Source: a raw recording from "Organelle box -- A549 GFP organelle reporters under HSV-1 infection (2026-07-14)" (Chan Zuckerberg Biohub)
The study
Live A549 human lung adenocarcinoma cells, each well carrying one GFP-tagged organelle marker, are left uninfected or given mCherry-tagged herpes simplex virus 1 (HSV-1) at MOI 3 and imaged every 3 h on a spinning-disk confocal.

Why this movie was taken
It is one of 32 infected fields for this marker (wells C2, D2), with 18 uninfected control fields (A2, B2); it was not chosen for what it shows. Four panels of one field: top left, GFP marker, maximum projection that may not span the whole cell depth; top right, label-free phase, one plane; bottom left, virus mCherry (fills infected cells), one plane; bottom right, Hoechst (DNA), one plane. The archive names the marker EDC4 (P-bodies), but this is doubtful: the pattern matches ATG101 (autophagosome formation sites) on other plates, so lines may have been swapped. Six frames, at 0, 3, 6, 9, 12 and 15 h after virus addition; 0.351 µm per pixel. Fluorescence has fixed contrast, gamma 0.7, and can saturate; bleaching, drift and focus are uncorrected. Cells can move, divide or detach unseen between frames.

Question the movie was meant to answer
Do the GFP marker's pattern, cell shape, nuclei and viral mCherry signal change over 15 h after HSV-1 is added, and if so, when and in which cells?

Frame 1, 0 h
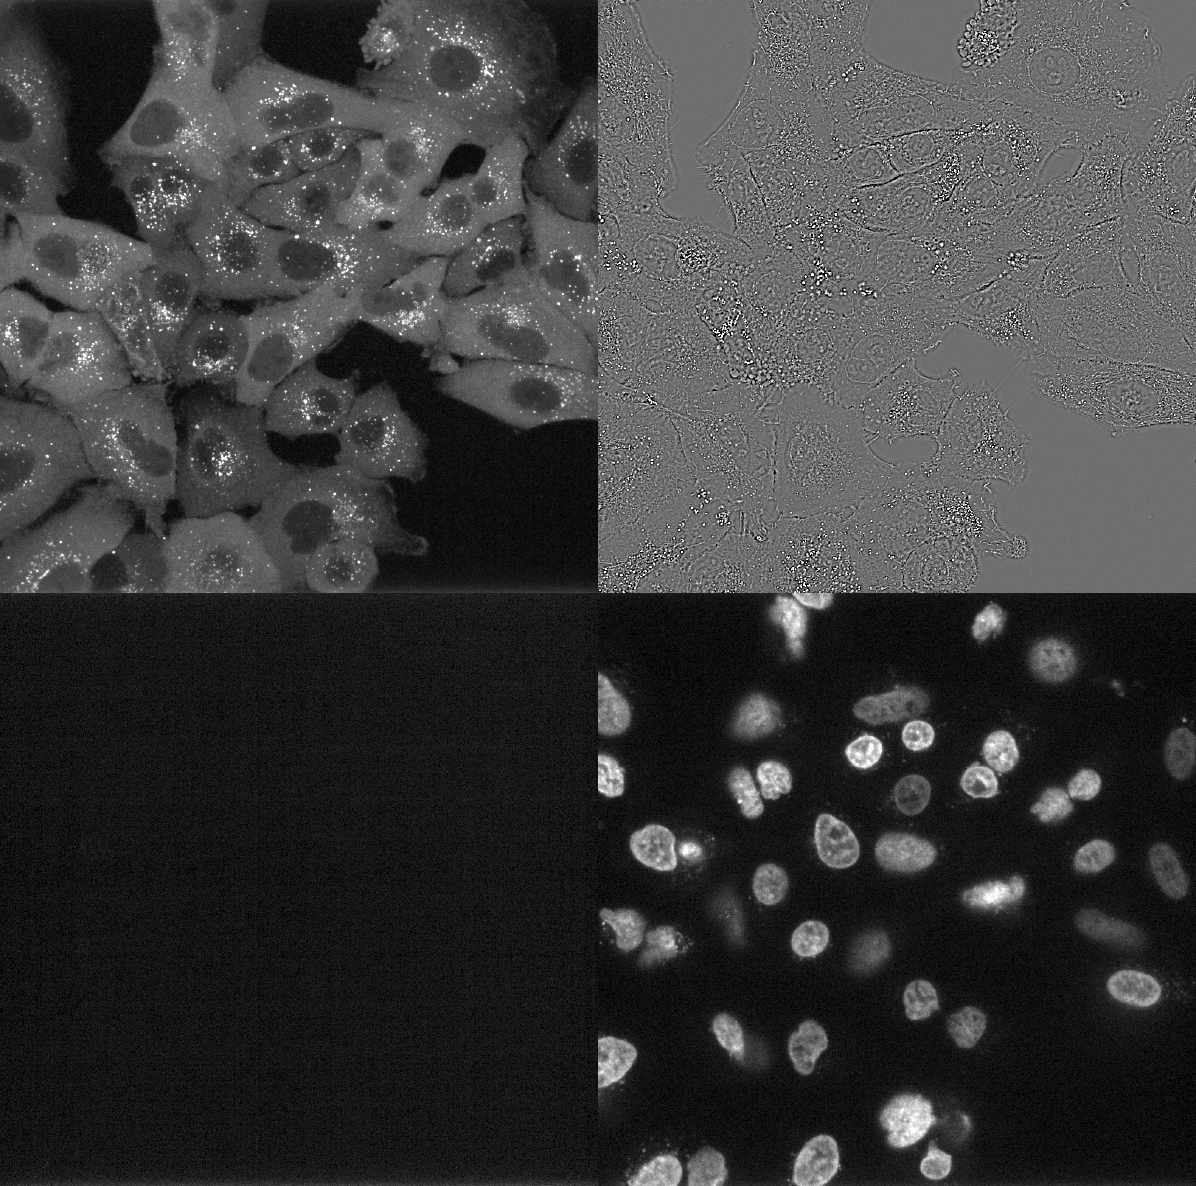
These A549 lung epithelial cells are at the start of a possible HSV-1 infection, and none yet shows viral gene expression: the mCherry signal is at background everywhere. That fits time zero, because a virus that has just entered must still carry its genome to the nucleus and express the reporter before a cell can fill with mCherry. Absence of signal therefore cannot say which cells have taken up virus.

The cells are spread and flat, joined in a patch with open gaps, and most have intact interphase nuclei with textured chromatin and dark nucleoli. Dim, blurred nuclei probably lie outside the single Hoechst plane. A rounded, granular cell and a compact DNA body beside one nucleus suggest a little stress or death before any viral effect.

The GFP-tagged protein is spread through the cytosol, largely excluded from nuclei, and concentrated in many small puncta, often clustered beside the nucleus. These could be P-bodies, which hold mRNA decay factors (EDC4), or autophagosome formation sites (ATG101); their pattern alone cannot settle it. Both are plausible targets: in other work, HSV-1 degrades host mRNA through vhs (PMC6821131), and its ICP34.5 can restrain autophagy by binding Beclin-1, though how strongly depends on cell type (PMC9655901). The experiment asks whether puncta, nuclei and cell shape change as mCherry appears.

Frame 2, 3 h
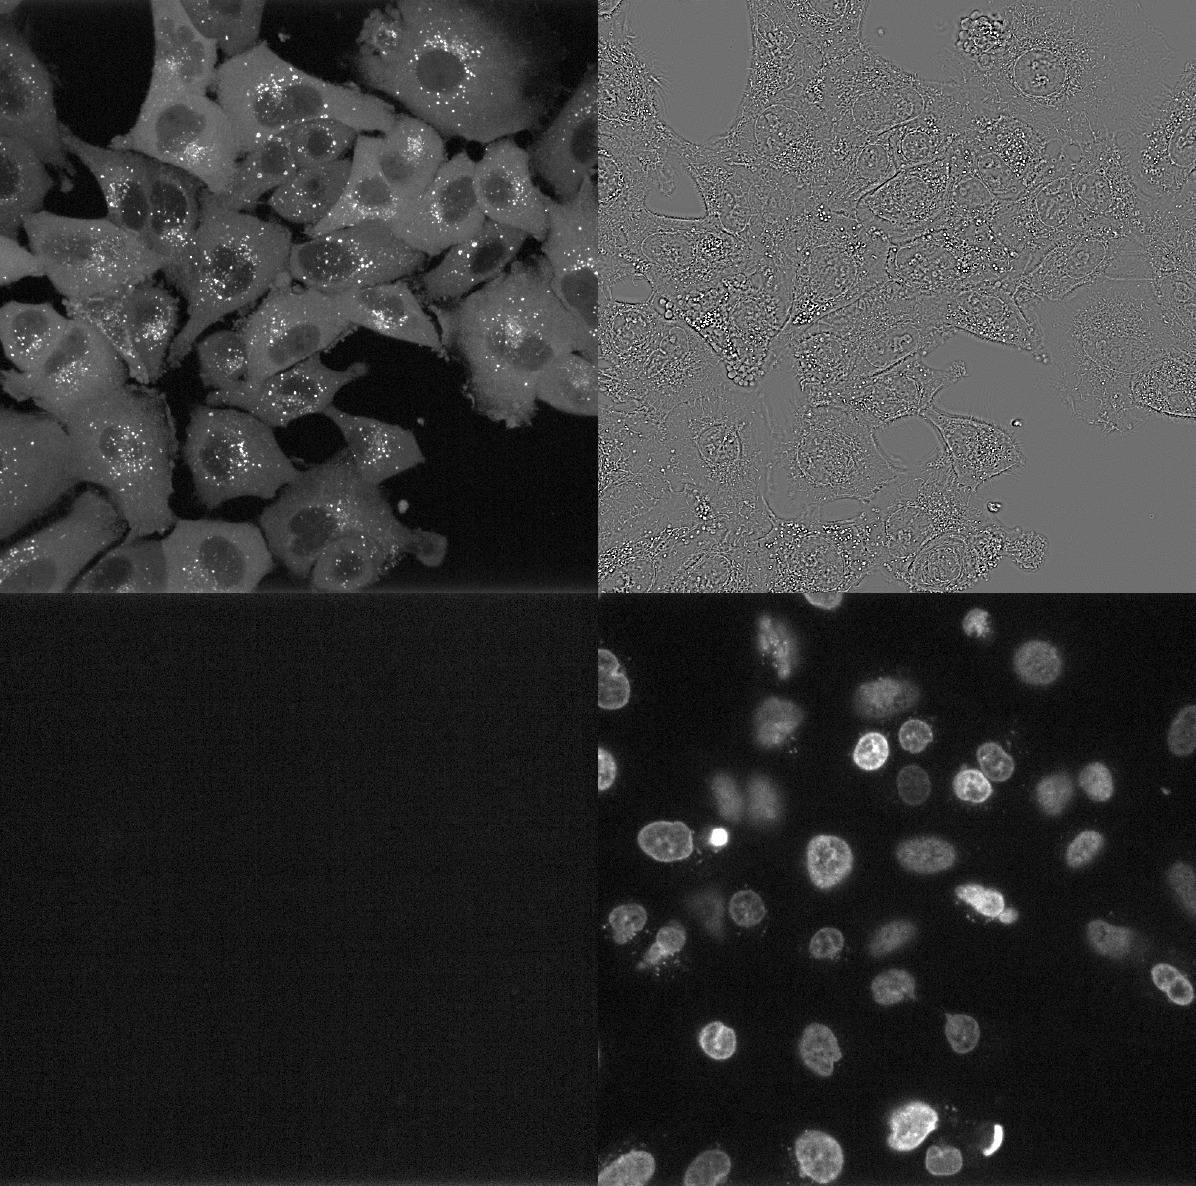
The cells are still behaving as motile epithelial cells, and none has yet made detectable viral reporter: mCherry stays at background at 3 h. HSV-1 genomes may already be in nuclei with immediate-early genes active, as other work would predict, but reporter translation and mCherry maturation lag behind, so this frame cannot identify infected cells.

Cells slide past one another and reshape the gaps in the patch. At its right margin, one cell spreads broadly with a ragged edge as its neighbour moves away, so adhesion and actin-driven movement continue. The GFP-tagged protein remains in perinuclear puncta over a diffuse cytosolic pool. Both are slightly weaker than at 0 h, but uninfected fields lose detectable puncta over the same 3 h, so this early dimming is no sign of infection.

The compact DNA body noted earlier is now smaller and far brighter, consistent with pyknosis. Near the lower edge, a dim DNA patch has given way to a bright crescent beside granular, blebbed cytoplasm, probably another dying cell, although focus may contribute. Without mCherry, background death is as plausible as a viral effect. Most other nuclei keep interphase texture.

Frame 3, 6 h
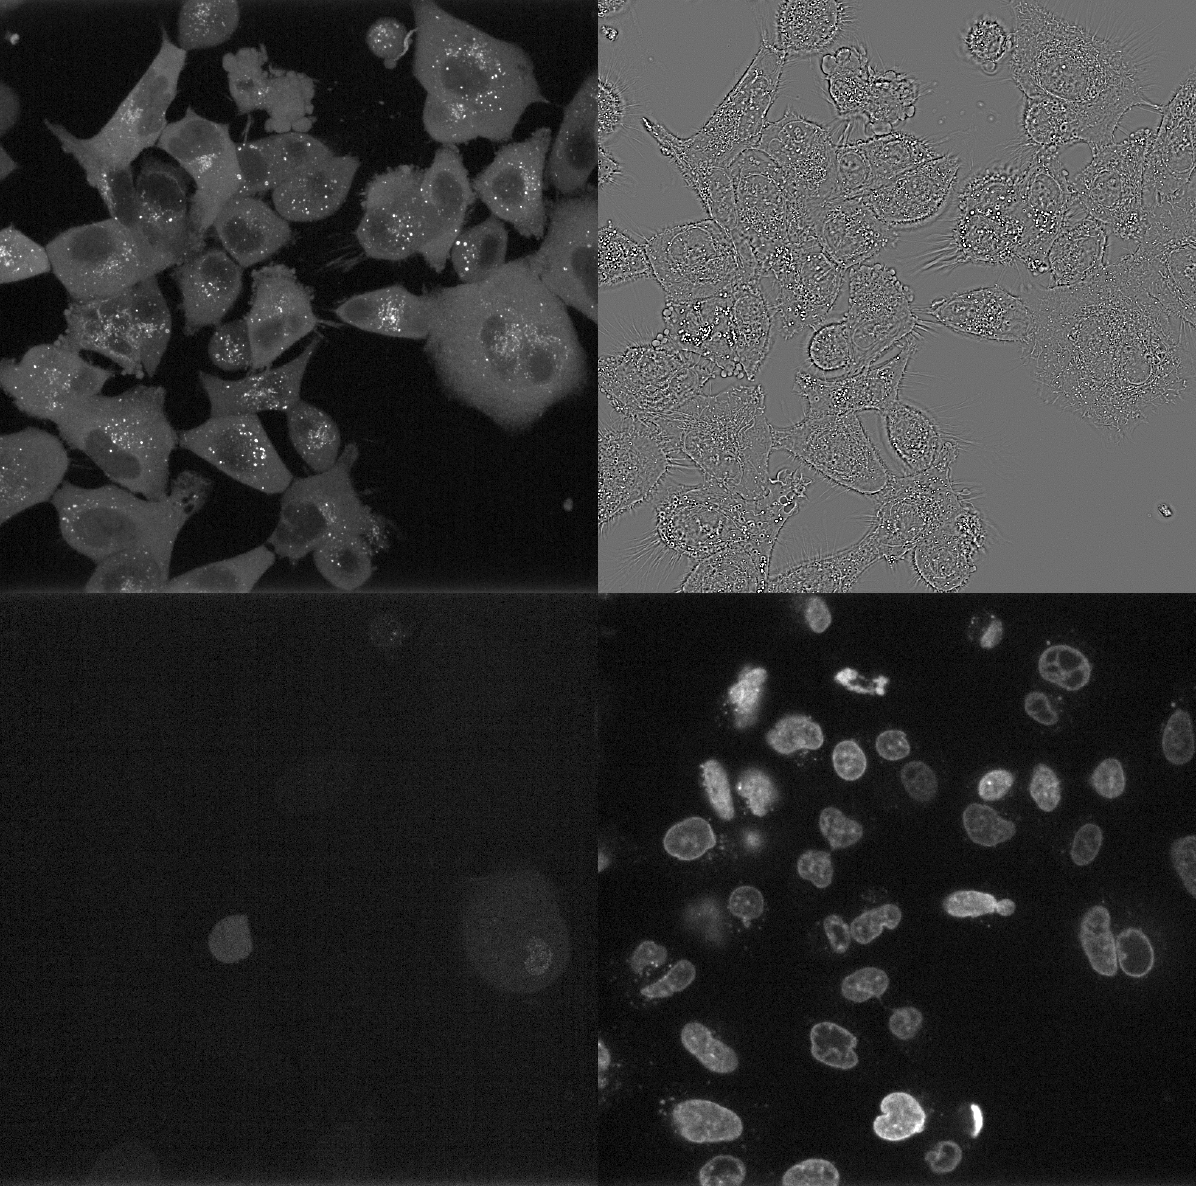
Viral gene expression is now detectable. A small, rounded cell near the patch centre fills faintly with mCherry, and the large spread cell at the right margin has weak cytoplasmic signal, stronger over one of its two apparent nuclei; a cell at the lower edge and one or two others are only just above background. The granular cell already rounded at 0 h carries faint mCherry specks, which may be reporter, virus-laden debris or autofluorescence. The mCherry-bearing nucleus of the large cell has lost its textured interior and keeps Hoechst mainly at its rim. In other HSV-1 work, growing viral replication compartments push host chromatin outward in this way (PMC6832731). A few other nuclei also look hollowed without clear mCherry; they may be infected below detection, but enlarged nucleoli or focus could contribute.

The sheet has contracted abruptly: GFP-filled cells cover about 56% of the field against 75% at 3 h, with gaps widened and fine, hair-like retraction fibres left where adhesions still hold. Uninfected fields keep spreading over the same interval, so this weakened adhesion is probably a response to the virus or its inoculum, occurring in cells that still lack reporter. Yet the large mCherry-positive cell remains spread, so contraction and reporter level are not tightly linked. Near the upper edge, one cell has blebbed and condensed its DNA into a thick, irregular bar. Mitosis and apoptosis both fit; dividing cells in an uninfected field bleb in a similar way.

GFP-tagged puncta persist, including in both clearly mCherry-positive cells, but look dimmer in many cells; bleaching or focus could explain that.

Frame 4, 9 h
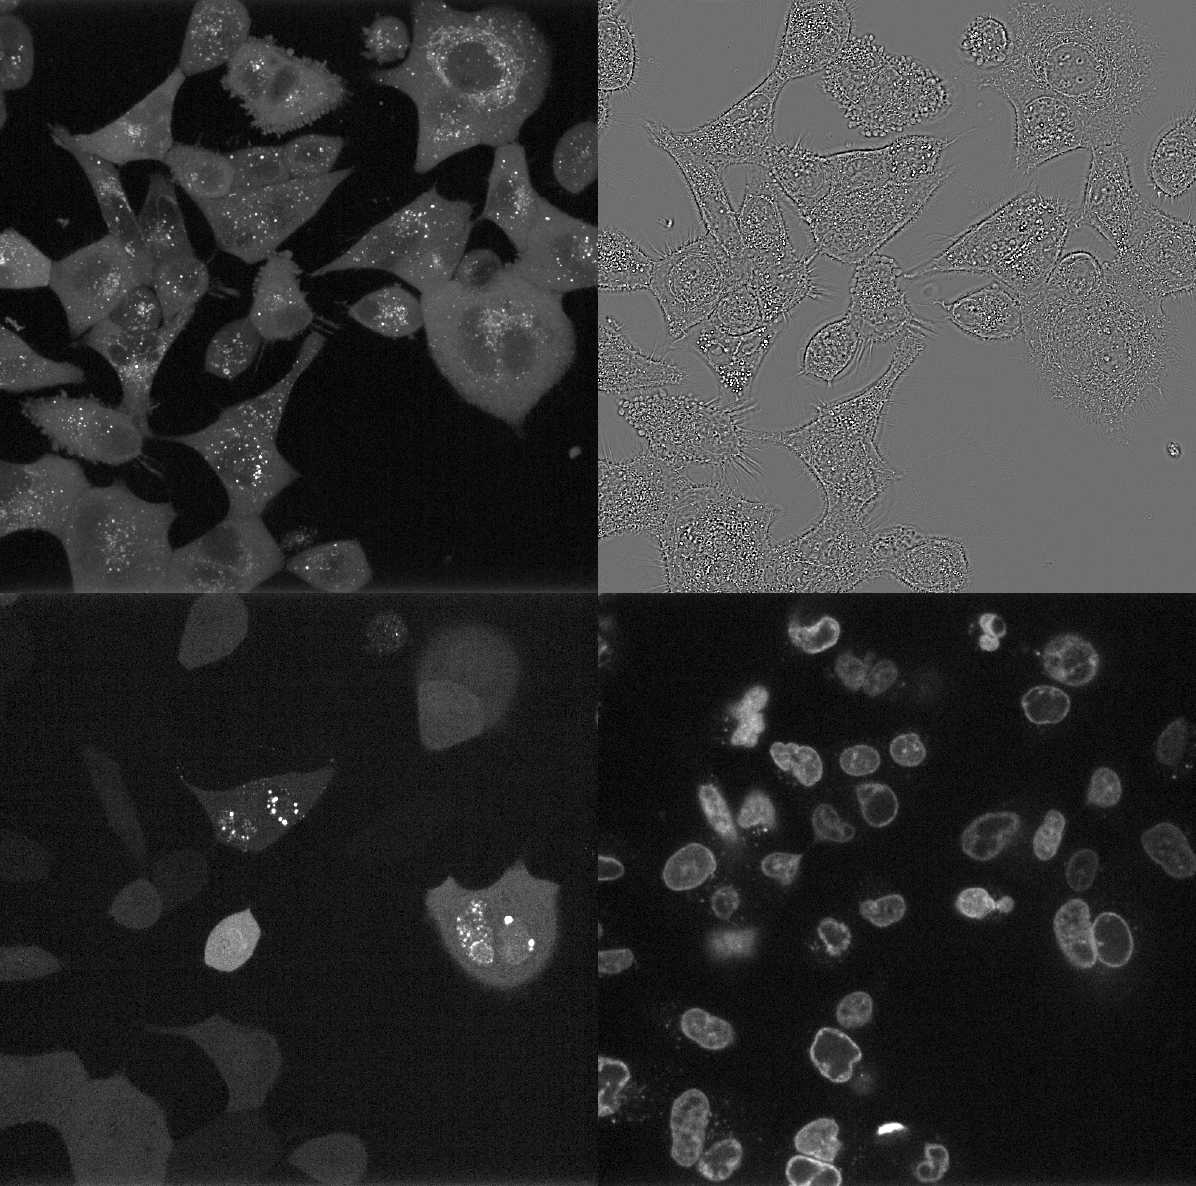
Viral gene expression has spread from two clearly positive cells to about sixteen, at very different levels, consistent with asynchronous infection. The small central cell and the large two-nucleus cell at the right margin have brightened strongly, while faint cytoplasmic mCherry has appeared along the lower edge and elsewhere.

The large cell and a newly positive cell in the upper patch also carry bright mCherry foci over both of their nuclei. If the tag is on a structural protein, these could be nuclear assembly sites or aggregates, as some capsid-protein (VP26) fusions form (PMC3432071); the construct is not specified.

More nuclei now show rim-biased Hoechst, many in mCherry-positive cells. One already hollow at 6 h, low in the patch, is now faintly positive, supporting replication compartments that preceded detectable reporter.

GFP-tagged puncta persist in positive and negative cells, but the faintly mCherry-positive giant cell in the upper right has also gathered the protein into a dense network of strands around its nucleus. That suggests recruitment to a membrane or other elongated scaffold.

The blebbed cell near the upper edge now holds two intact-looking interphase nuclei, so it was dividing. A few cells, including the giant one, have respread, but the patch as a whole covers slightly less of the field than at 6 h, so the contraction has not reversed.

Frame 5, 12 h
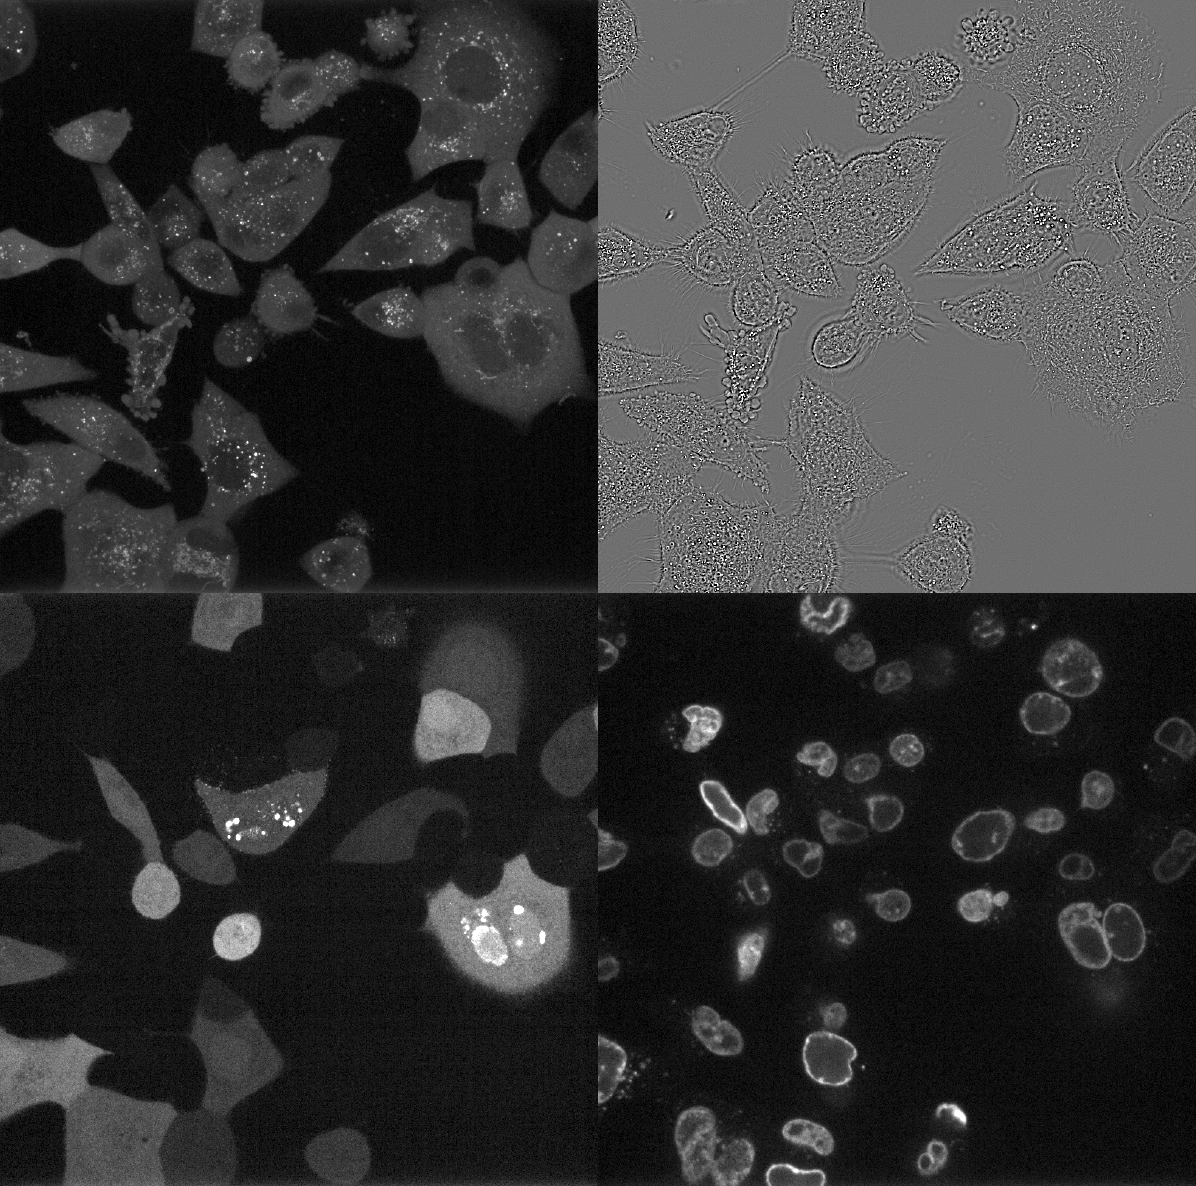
Infection is advancing from reporter expression to large-scale nuclear remodelling. Most cells in the field now carry some mCherry, and many already-positive cells have brightened, including the smaller of the overlapping pair in the upper right. In the two-nucleus cell, a small mCherry body over one nucleus has become a large, bright domain where Hoechst is now depleted and chromatin is displaced aside. This match favours a growing viral replication or assembly compartment over a simple aggregate.

The thin spindle cell's nucleus has gone from textured to a sharp chromatin rim as its mCherry rose. The low-patch cell has an equally hollow nucleus with only modest mCherry, so reporter level is a poor measure of nuclear stage.

The GFP-tagged protein rearranges differently from cell to cell. The bright central cell has rounded and has fewer puncta besides one intense focus. In the mCherry-positive giant cell the strand network has gone, leaving discrete puncta around the nucleus, so that arrangement was transient. A positive lower-edge cell has meanwhile built a dense perinuclear meshwork of strands, and the two-nucleus cell shows a few short, curved filaments. Many other infected cells keep ordinary puncta. One vacuolated, mCherry-negative cell has collapsed into long blebs around brighter DNA, probably dying, with cause uncertain.

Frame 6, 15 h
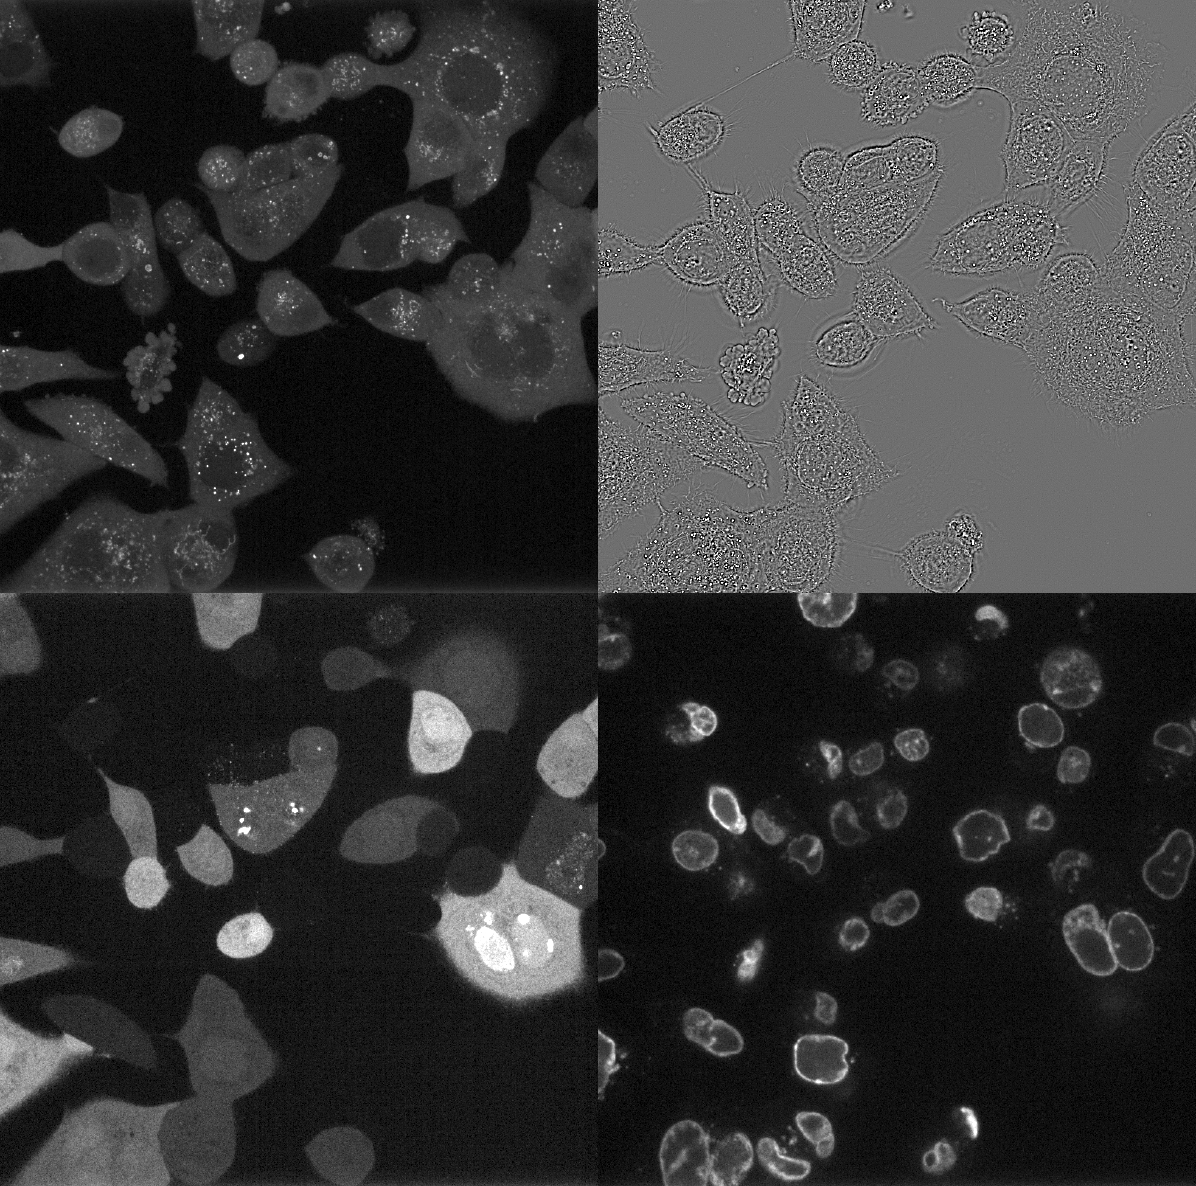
Infection is deepening within cells while late-expressing cells join in, yet the infected cells visible here have not collapsed. Diffuse mCherry rises in several cells, notably the smaller overlapping cell and one at the right margin. A neighbour of the two-nucleus cell, barely above background at 12 h, now has clear though modest mCherry and many foci over a large, hollow nucleus; delayed primary infection or cell-to-cell spread could explain its timing.

The smaller overlapping cell's nucleus, already bounded by a Hoechst rim, now has a smoother interior filled with mCherry, as expected for expanding viral compartments. The two-nucleus cell's domain persists, while the upper-patch cell has fewer foci in this plane, possibly merged or out of focus. Small mCherry specks lie beyond that cell's upper border, over neighbours that are only now faintly positive; they could be virus particles or reporter debris.

GFP-tagged structures still diverge between cells. The bright central cell retains one intense focus, while the lower-edge cell's meshwork has opened into elongated, branching strands, which are atypical for P-bodies. The giant upper-right cell keeps its ring of puncta. The blebbed mCherry-negative cell has compacted further, supporting death without detectable reporter.

